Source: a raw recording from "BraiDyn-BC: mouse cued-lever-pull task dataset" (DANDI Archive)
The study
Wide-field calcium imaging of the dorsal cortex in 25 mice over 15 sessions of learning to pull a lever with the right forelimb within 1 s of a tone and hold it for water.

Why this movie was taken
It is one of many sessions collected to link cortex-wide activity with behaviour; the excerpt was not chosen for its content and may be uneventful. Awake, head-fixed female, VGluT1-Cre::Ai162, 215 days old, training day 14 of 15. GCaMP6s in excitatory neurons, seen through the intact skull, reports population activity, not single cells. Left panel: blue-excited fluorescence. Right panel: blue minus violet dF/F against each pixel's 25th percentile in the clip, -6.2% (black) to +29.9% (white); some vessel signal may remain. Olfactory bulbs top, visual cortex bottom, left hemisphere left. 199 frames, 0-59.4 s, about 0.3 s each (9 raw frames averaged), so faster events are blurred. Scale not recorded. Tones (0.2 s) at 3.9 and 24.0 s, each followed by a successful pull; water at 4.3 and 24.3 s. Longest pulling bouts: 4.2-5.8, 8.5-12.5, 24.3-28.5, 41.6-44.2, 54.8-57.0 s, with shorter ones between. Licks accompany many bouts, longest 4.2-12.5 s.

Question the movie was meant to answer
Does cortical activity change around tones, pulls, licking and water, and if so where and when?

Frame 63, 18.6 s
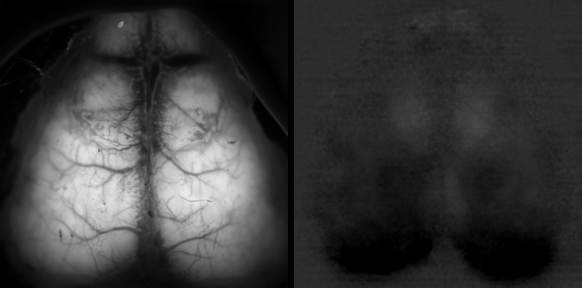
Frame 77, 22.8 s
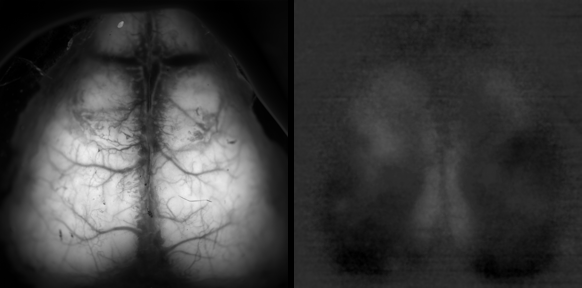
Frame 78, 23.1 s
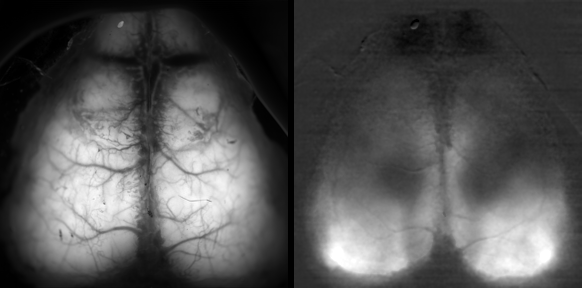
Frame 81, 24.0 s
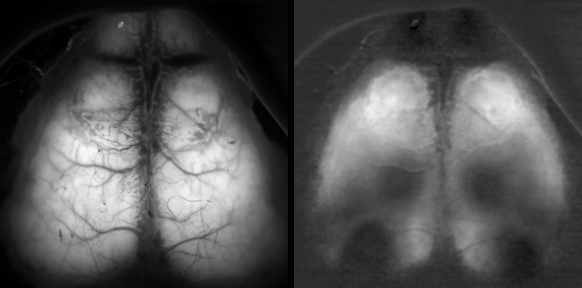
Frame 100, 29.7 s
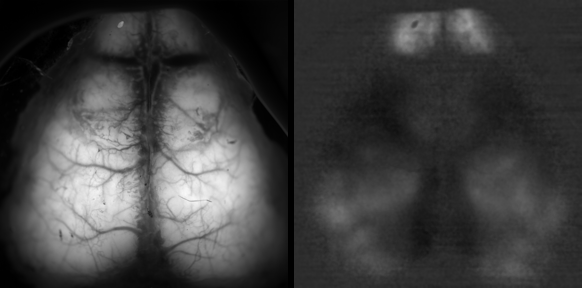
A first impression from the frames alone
Two-sided visual cortex flips from floor to near ceiling within one 0.3 s step, before the tone. Seen: both visual cortices are near the display floor at 22.8 s and near its ceiling at 23.1 s. No tone, pull or lick is recorded then. The brightest sites are posterolateral and mirrored. Faint skull and bulb edges appear at 23.1 s, so a slight shift of the view accompanies it. My notes record the rise in raw blue fluorescence and a later violet dip, which fits firing followed by blood inflow. Inference: a rebound volley after visual quiet, an unlogged light change, an eye or lid movement, or an aberrant synchronous burst. No other visual event in this minute is as large or as abrupt.

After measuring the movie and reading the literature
A sudden two-sided burst in visual cortex
Between lever pulls, the visual areas on both sides of one mouse's brain lit up together within a third of a second and faded in about a second; similar but mostly smaller visual bursts were seen in four of five other recordings, no link to the coming tone was found, and the cause (a quiet-waking burst, an eye movement or something else) was not tested.

What was not tested comes first: no eye or face video, raw 30 Hz frames or light log could be read, so the cause is open.

What is seen is one event in one mouse. Between pulls, both visual cortices of mouse #130 went from slightly below baseline to about 25% above it in one 0.3 s frame (22.8 to 23.1 s), with mirrored peaks and a weaker retrosplenial rise. The step, 28-30 points, was three times any other visual step of the minute and faded within about 0.9 s. It looks neural: blue rose by the same amount, the implied violet did not rise, and off-tissue pixels did not move. The violet dip 0.9 s later fits blood inflow but overlaps the tone and pull. Averaging nine raw frames could not make the step, but it hides lag and rhythm.

The slight view shift is 0.16 pixel and can fake under 1% dF/F. It is probably a bias of the published motion correction: its sign flips when frontal cortex is bright, and painting the event's brightness on a still image biases intensity registration by the same amount. A brightness fit predicts only part of it and one movie correlates weakly, so a small twitch is not excluded.

One rule found 20 visual-dominant steps in five of six movies, from four mice; mouse #53 had one nearly as large (25.6 points), the others were smaller, and #130 had none on day 2 and one at rest. Two of the 20 were strongly one-sided. Nineteen of 20 lay outside pulls and licks, but the rule discards the cortex-wide steps that often accompany pulls. Among the 36 largest visual steps chosen without it, 11 were in active frames against about 12.8 expected, so a general tie to stillness is not supported. Events are not concentrated before tones (3 against 2.0, p=0.32).

The best guess, about 42%, is a synchronous quiet-waking burst. Nearest in print is spontaneous 5-Hz activity shared by visual and retrosplenial cortex (PMC12894671), with 3-6 Hz epochs in V1 during immobility. No rhythm was seen here. An eye or lid movement, about 32%, is nearly as likely: saccades drive V1 without retinal input about three times a minute, near the mean rate found, although counts ranged from 0 to 8 per movie. Light reaching the eye and aberrant bursts are less likely.

The source paper plots visual traces but does not describe these bursts in the passages read. Aligning the dataset's eye videos and 30 Hz frames to the bursts would decide between the two.

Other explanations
1) Saccade, blink or lid movement - about 32%. For: abrupt, needs no load signal; V1 responds to saccades even in TTX-blinded mice, which in head-fixed mice occur 3.1 per minute, against 20 events in 6 minutes here; one-sided events fit. Against: counts range from 0 to 8 per movie, so the rate match is loose; reported responses are in single direction-tuned cells. Not run: eye video.
2) Unlogged light or outside stimulus - about 9%. For: visual pattern. Against: dark box, light shields; off-tissue pixels flat, though these exclude only light reaching the camera, not light reaching the eye.
3) Aberrant interictal-like burst - about 8%. For: large, brief, bilateral. Against: those are mostly Emx1-Cre;Ai93, largest anterolaterally, only occasionally visual; authors report none (Fig. S2 not seen). Ai162 did not appear in the passages read.
4) Tone anticipation - about 4%; 3 of 20 events before tones against 2.0 expected, a small sample.
5) Motion, splice, haemodynamic or display artefact as main cause - about 3%.
About 2% other.

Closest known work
Nearest: PMC12894671 (opened in passages): spontaneous 5-Hz bouts in V1 with retrosplenial cortex, widefield voltage imaging, awake mice. Same: visual plus retrosplenial, spontaneous. Differs: voltage, rhythm resolved, no lever task; here one smeared peak.
PMC6367010 (opened in passages): 3-6 Hz rhythm in V1 in waking immobility, abolished by movement. Differs: laminar electrodes, no cortex-wide map.
PMC9534749 (opened in passages): saccade responses in V1, including without retinal input. Differs: single units, eyes tracked.
PMC5604087 (opened in passages): aberrant events in GCaMP6 lines. Differs: genotype, mainly anterolateral.
PMC5883328 (opened in passages): arousal effects on V1; background only.
Left as new: only the description of such bursts in this lever-task dataset.

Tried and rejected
Tone anticipation: no excess. A body twitch shown by the sub-pixel shift: the shift follows front-back brightness at zero lag (r 0.50-0.80 in five of six movies, 0.15 in other5), flips sign with frontal activity, and a no-motion synthetic frame gives a registration bias of the same size. Against this: a brightness fit predicts only 0.11 of 0.17 px at frame 78 and 0.06 of 0.18 at frame 82, and uncorrected frames were not available, so a small twitch is not excluded. Light on the camera, splice, saturation: excluded. Fixed V1-to-frontal wave: not consistent. Rhythm: not testable. Stillness as a general property of large visual steps: not supported without the dominance rule. Parts of checks failed and were rerun as 23 and 35.

